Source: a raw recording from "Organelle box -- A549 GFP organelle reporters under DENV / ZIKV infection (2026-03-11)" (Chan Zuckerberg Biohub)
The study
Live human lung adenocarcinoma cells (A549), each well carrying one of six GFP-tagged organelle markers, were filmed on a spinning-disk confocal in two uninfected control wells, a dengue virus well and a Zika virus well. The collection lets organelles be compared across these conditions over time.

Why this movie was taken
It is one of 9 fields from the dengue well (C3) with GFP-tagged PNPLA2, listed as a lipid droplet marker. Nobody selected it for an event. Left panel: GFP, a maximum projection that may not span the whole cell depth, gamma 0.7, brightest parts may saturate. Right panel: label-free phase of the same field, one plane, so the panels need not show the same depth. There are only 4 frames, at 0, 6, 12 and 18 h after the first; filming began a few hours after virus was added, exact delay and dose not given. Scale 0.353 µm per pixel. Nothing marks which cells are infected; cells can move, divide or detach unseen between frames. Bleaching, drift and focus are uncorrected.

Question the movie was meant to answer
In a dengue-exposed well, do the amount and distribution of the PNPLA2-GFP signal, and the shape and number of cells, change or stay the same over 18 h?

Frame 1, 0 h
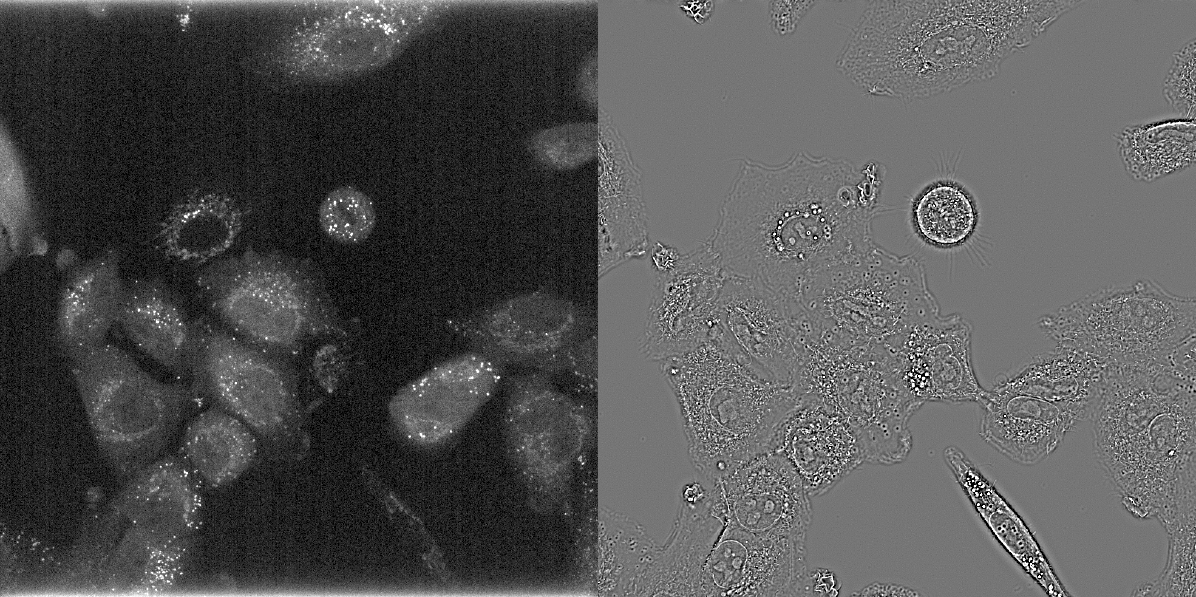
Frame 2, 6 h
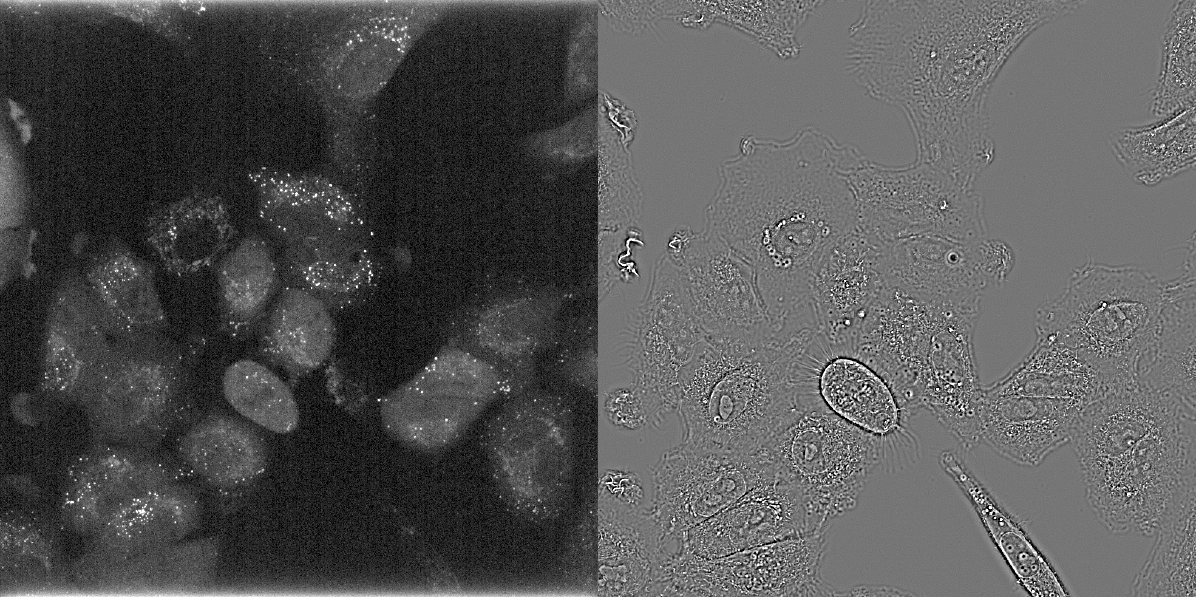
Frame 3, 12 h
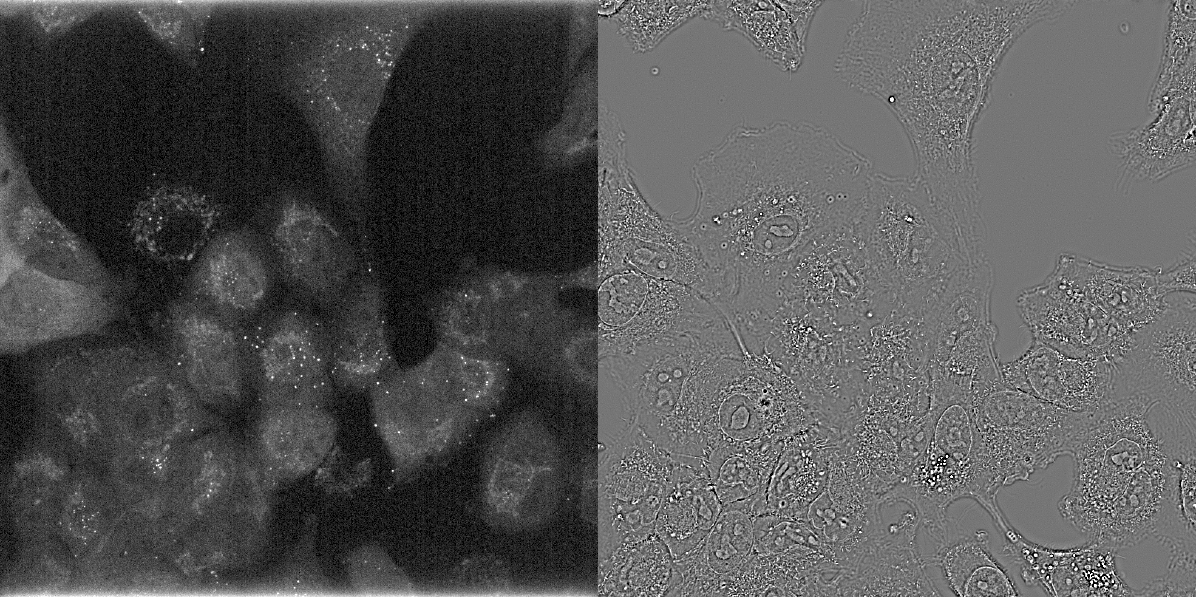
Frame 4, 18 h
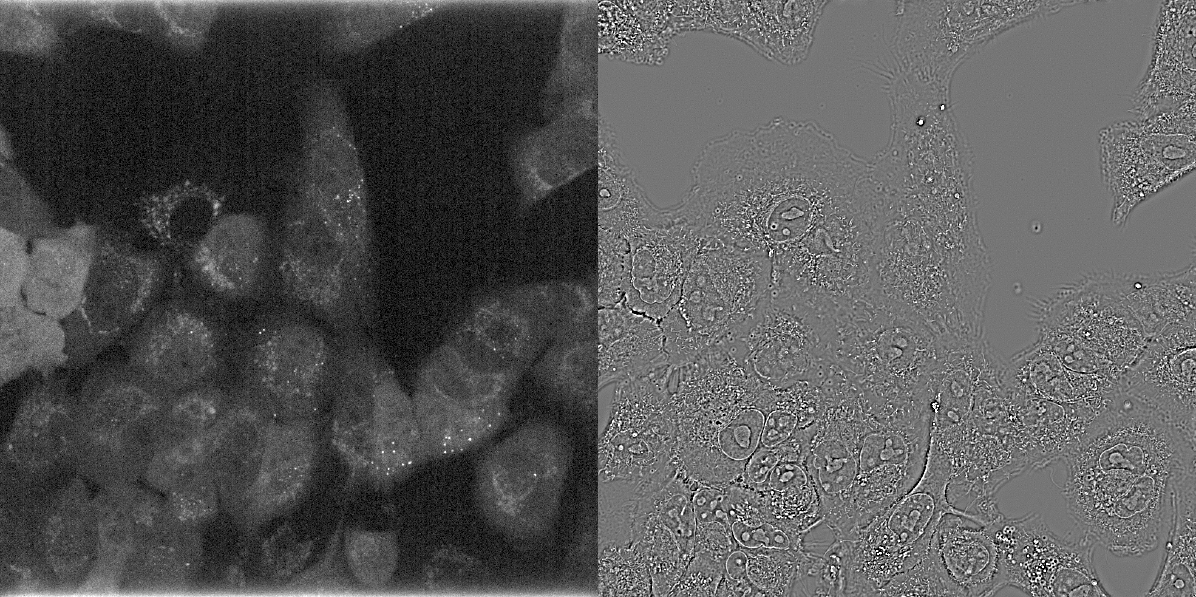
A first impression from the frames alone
PNPLA2 leaves bright puncta after a delay, unevenly between cells, while the diffuse pool holds. Frames: punctum density is steady from 0 to 6 h, then falls from about 23 to 11 to 6 per 1,000 µm² while the haze does not dim. Some cells keep sharp spots beside neighbours that have lost them. Known: PNPLA2 shuttles between cytosol and droplet surface, and dengue has been linked to lipophagy in hepatocytes. Inference: a delayed, cell-by-cell change in droplet content or enzyme recruitment. Other fields of this well behave similarly, but with one dengue well, starvation or crowding explains it equally well.

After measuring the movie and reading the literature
Lipase spots fade late in dengue-well cells
In one dengue-exposed well of lung cells, bright spots of a fat-digesting enzyme were steady for six hours in two of two identified fields and then fell by more than half by 18 hours, whereas spots did not fall from 6 to 12 hours in one Zika and three uninfected fields; the cause is untested.

PNPLA2 (ATGL) is the lipase that begins triglyceride breakdown on lipid droplets. Three tests this claim needs cannot be run: viral antigen per cell, neutral lipid in the same cells, and replicate dengue wells. Cause and mechanism are therefore untested.

What is seen: in the main field puncta hold for 6 h and then fall, 25.8, 26.4, 16.5, 10.0 per 1,000 µm², with counts from 562 to 277. The field's diffuse median does not fall. From 6 to 12 h the density ratio is 0.63 here and 0.68 in DENV_7, so 2 of 2 identified dengue fields fall (3 of 3 with a folder that is probably DENV_2, 0.64). It is 0.96-1.11 in 0-of-4 falling other fields: one Zika and three uninfected. This is the boldest claim I keep, and all its positive fields share one well.

Several measurements cut against a broader claim. The Zika field loses as much by 18 h, but nearly all before 6 h. One uninfected field loses about half (29.0 to 15.1) and at the lowest threshold matches the main movie (0.67 against 0.68). The probable DENV_2 field shows no delay. Of three tagged cells followed by hand, one loses spots (43 to 11); two keep their count and only grow in area, and diffuse signal falls in those two. Refractile phase spots do not fall. A granular cell, probably untagged, loses bright granules too (14 to 4).

Could the projection produce it? Partly. Spots are broader at 18 h. Blurring early frames to that width lowers density only to about 22, against 10 observed, and at 12 h there is no broadening although density has already fallen. A basal plane missing from the projection would not look like blur and remains possible. With only four frames, the timing is known to 6 h. Crowding alone fails: one uninfected field reaches 90% cover without loss.

I commit to a dengue-associated loss of droplets, or of PNPLA2 from them, at about 40%, with a well or handling effect close behind at 33%. The first reader's counts and delay are confirmed for this field; "starvation or crowding explains it equally well" is narrowed, since crowding does not but handling still might.

The record has no paper. The nearest work I opened, a review (PMC11051834), lists dengue lowering droplets in Huh-7.5, HeLa and HepG2 and raising them elsewhere. What is left as new is A549 and the live course of PNPLA2 puncta, so this is a new case of a known kind.

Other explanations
1. Well or handling effect without infection (medium or serum, nutrient use, position): about 33%. For: one dengue well; un1_3 also falls; the record does not state mock treatment. Against: the 6-12 h fall is absent in two uninfected wells and the Zika well. Not separable here.
2. Focus, or basal planes lost from the projection: about 15% as main cause. For: spots broaden at 18 h in infected-well fields only, and the granular cell's bright granules fall 14 to 4. Against: width-matched blur takes 25.8-26.4 only to 21.4-22.0, and there is no broadening at 12 h. Gaussian blur does not mimic a missing z-plane, so this part is untested.
3. Crowding or cell spreading: about 7% as sole cause. For: largest fold loss in the crowd; two followed cells lose density by area growth alone. Against: total count halves; un2_6 reaches 90% cover without loss; the lower-right cell at the island's edge loses 43 to 11 spots.
4. Bleaching: about 3% as main cause. For: diffuse signal falls in 2 of 3 followed cells and the granular cell's mean falls 81 to 72. Against: un2_6 is flat under the same schedule, and spots in the main movie do not fall from 0 to 6 h.
5. Cell turnover: about 2% as sole cause. Bright, less punctate cells enter, but total count halves.

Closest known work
Nearest: PMC11051834 (opened), review whose table lists dengue-2 lowering droplets in Huh-7.5, HeLa and HepG2, and raising them in BHK and leukocytes/macrophages; Zika goes either way by cell type. Same: direction in several lines. Left as new: A549 (no dengue or Zika A549 entry), and the live time course of PNPLA2 puncta.
PMC7662613 (opened passages): review; early droplet biogenesis, then lipophagy, in dengue and Zika; dengue lowers droplet volume. Same: a delayed loss. Differs: lipophagy model, no live PNPLA2.
PMC9667116 (opened passages): Zika lowers droplet number and size in Huh7. Differs: virus, cell type, lipid staining.
PMC7316345 (opened passages): ATGL-driven lipolysis aids hepatitis C assembly; that virus raises droplets. Differs: virus, direction.
PMC12645520 (opened passages): cholesteryl-ester droplets in flavivirus infection; ATGL inhibition has a modest effect on Zika. No ATGL localisation in the passages read.
PMC11721518 (opened passages): GFP-ATGL placement on droplets depends on DFCP1 in starved U2OS. Relevant to the starvation or recruitment rival.
PMC3669214 (opened passages): PNPLA-family lipases have droplet and cytoplasmic pools.
PMC13116223 (opened passages): long, dense A549 culture accumulates triacylglycerol, opposite to a crowding loss, over weeks.

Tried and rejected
Noise, crowding and bleaching as sole causes, and in-plane blur as main cause, were tested and not supported. Limiting to dim cells kept the pattern (main 15.4, 19.1, 9.4, 6.7; DENV_7 17.7, 17.4, 9.2, 7.2; un2_6 15.9 to 20.5). Phase spots as an independent droplet count did not fall. A claim that infected and uninfected fields always separate was dropped: it fails at threshold 40. A claim that diffuse GFP holds in followed cells was narrowed to 1 of 3. Following the upper-edge pair was given up. A view of the extra folder failed and was replaced by a script. DENV_8, ZIKV_2 and uninfected2_5 were not opened.

